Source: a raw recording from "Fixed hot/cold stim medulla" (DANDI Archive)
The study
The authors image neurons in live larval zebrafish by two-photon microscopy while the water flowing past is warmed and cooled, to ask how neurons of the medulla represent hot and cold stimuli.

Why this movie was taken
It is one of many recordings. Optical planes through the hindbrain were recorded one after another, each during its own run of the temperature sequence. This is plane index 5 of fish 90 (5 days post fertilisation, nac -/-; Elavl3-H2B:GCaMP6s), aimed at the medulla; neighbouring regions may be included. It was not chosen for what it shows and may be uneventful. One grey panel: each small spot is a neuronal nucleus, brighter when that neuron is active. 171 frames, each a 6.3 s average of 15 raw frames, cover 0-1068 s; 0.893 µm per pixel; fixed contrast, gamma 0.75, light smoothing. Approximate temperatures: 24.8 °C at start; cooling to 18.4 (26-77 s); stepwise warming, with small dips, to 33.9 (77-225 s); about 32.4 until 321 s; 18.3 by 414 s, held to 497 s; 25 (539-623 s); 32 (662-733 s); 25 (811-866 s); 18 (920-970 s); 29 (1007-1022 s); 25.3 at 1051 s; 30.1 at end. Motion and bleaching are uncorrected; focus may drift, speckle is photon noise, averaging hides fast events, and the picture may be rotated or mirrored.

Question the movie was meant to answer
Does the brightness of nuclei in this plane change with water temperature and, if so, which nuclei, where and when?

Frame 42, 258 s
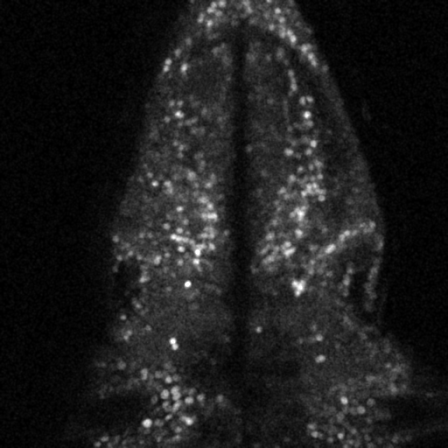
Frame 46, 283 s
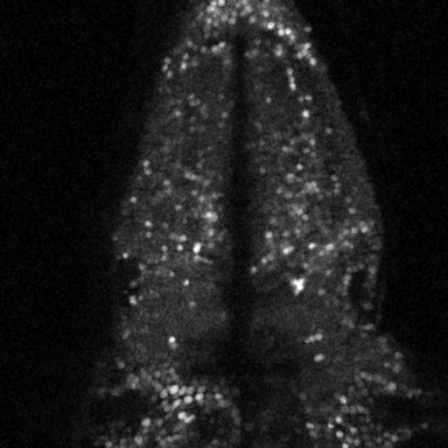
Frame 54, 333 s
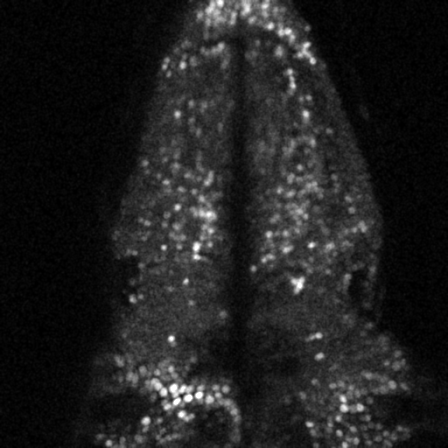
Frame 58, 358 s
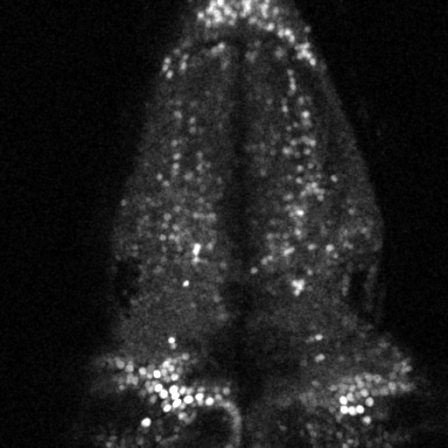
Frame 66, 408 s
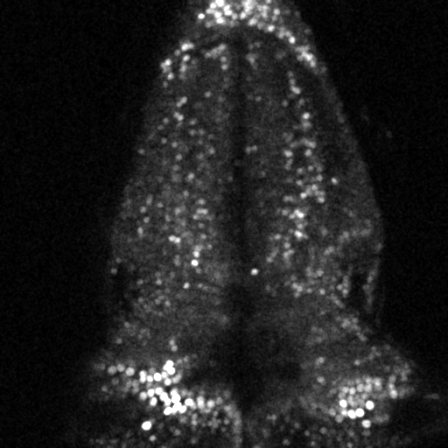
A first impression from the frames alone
A broad-end population builds late in warmth, peaks in the following cooling, then decays at steady temperature. Large nuclei emerge from about 239 s and 741 s, peak around 402 s and 829 s, then fade although the water stays at 18 °C and 25 °C respectively. The two peaks occur at very different temperatures, so neither absolute warmth nor absolute cold explains them. Many nuclei brighten and fade in place. Cooling from 25 °C, without a preceding warm hold, drives this arc little. The neurons could integrate accumulated heat, signal relief from heat or carry a slow modulatory state. Their position suggests cerebellum or the midbrain border, but orientation is not given.

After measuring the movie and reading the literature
Neurons that light up in the wake of heat
In one larval zebrafish, 86 neurons at the front of the hindbrain, probably in the cerebellum, respond little to cooling from room-like water but brighten strongly as the water cools after a long hot spell, and stay bright for tens of seconds after the temperature settles.

The observation stands, but in one fish only. At the broad end of this plane, on both sides, 86 nuclei chosen from the first temperature cycle change little during the opening cooling and first warming. They begin to brighten around 230-260 s, peak at 402 s as the water falls through 20 °C, and are still at half height about 50 s after it has settled at 18 °C. They fire again after the second hot spell, peaking at 823 s in water at 25 °C. The following cooling, from 25 to 18 °C, is as large as that second ramp and faster, yet gives about a fifth of the signal.

My selection rule could have favoured this contrast, so I repeated it using only first-cycle brightness. Of 112 such nuclei, 88 prefer cooling after heat and 24 prefer cooling from 25 °C; in plane 8 of the same fish, 86 of 93 do. Tissue moves with temperature, but at one fixed offset the signal covers its full range, and equal water temperatures give both dark and bright states. Drift, the indicator and frame averaging do not explain it. Clipping makes the first peak a lower bound.

Evidence against a general claim is strong. In fish 88, with the same temperatures, 112 of 129 broad-end nuclei prefer the cold cooling, and 105 of 112 do in fish 73, which had cooler heat. Depth was not matched, so either different cells were imaged or the response is peculiar to this fish. Deeper planes of fish 90 lack it.

The mechanism is open. In the main movie a product of heat memory and cooling predicts the second cycle best (R2 0.59), but the median single nucleus reaches only 0.10. In plane 8 delayed heat integration does better than the product (0.43 against 0.37) and the product is best in only 16 of 53 nuclei. So dependence on recent heat is shown for this fish; a role of cooling is not settled. A behavioural state after heat is also possible: the second peak has a dip at 804 s that the temperature lacks, shared by both sides, and no tail record exists.

The nuclei are not clearly larger than medullary ones. Their position suggests cerebellum, which is inference. The source paper was not found. The nearest opened paper reports slow temperature classes enriched in the forebrain (PMC10310322); what may be new is the place and the dependence on earlier heat. Two relevant papers could not be read. The deciding test is to vary heat length and cooling depth independently, with tail recording and matched depth, in several fish.

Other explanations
1. Delayed heat integration with no cooling term. For: best model in plane 8 (held-out 0.43 against 0.37); similar amount of warmth before both onsets (inferred). Against: main movie held-out -0.21. About 0.3.
2. Behavioural or arousal state after heat. For: double peak and dip not in the temperature; left and right share fast fluctuations (r 0.79 and 0.90); 29 of 358 medullary nuclei share them in plane 8. Against: only 2 of 392 do in the main movie. Not testable without tail data. About 0.3; compatible with rival 1.
3. Idiosyncratic slow or seizure-like event of this fish. For: one fish, very bright, slow, absent in two others. Against: four occurrences over two runs, amplitude rank repeats (rho 0.76 and 0.60), no consistent spreading front. About 0.15.
4. Adapting set point. Held-out -0.78 (main) and -0.11 (plane 8). About 0.04.
5. Drift, focus, indicator temperature dependence, bleaching, averaging. Matched offset and matched temperature give both dark and bright states; 6.3 s averaging cannot create a 100 s event. Below 0.03. The movie is a single plane, not a projection. Saturation flattens peak 1; averaging hides any fast burst structure underneath.

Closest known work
- PMC10310322 (opened by passages), the nearest: eLife 2023, temperature coding across the larval zebrafish brain. Same: slow heating and cooling classes, nonlinear classes, and cited earlier neurons that integrate temperature. Differs: the slow classes are enriched in the forebrain; the passages read mention no cerebellar population active after heat. Left as new: the location and the dependence on heat up to minutes earlier, in one fish.
- PMC12151342 (opened by passages): temperature and swim mixed-selectivity over seconds; no matching population in the passages read.
- PMC9519051 (opened by passages): cerebellar granule cells needed for minute-scale immobility after an inescapable vibration. Similar probable region and after-threat timing; vibration, not heat.
- PMC5985529, PMC7299501: attempted, not in the open collection; an important gap.
- PMC6589718 (not opened; abstract): human offset analgesia, a loose analogy.

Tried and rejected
- Heat memory times cooling as the established mechanism: withdrawn; it wins in the main movie but not in plane 8.
- Additive heat plus cooling: held-out -1.03 and -0.38.
- Absolute hot or cold, cooling rate, single heat integral, adapting set point: poor on held-out cycle 2 in the main movie.
- Motion, focus and indicator artefacts: rejected.
- Distinctly large nuclei: not supported.
- Spreading wave: half-rise is weakly related to distance from the midline in the main movie, with opposite signs in the two cycles (rho 0.26, -0.26), and in plane 8 in the first cycle only (rho 0.43, p 0.001; second 0.11); half-decay shows none.
- Replication in other fish: not found.
- First registration script failed; redone.

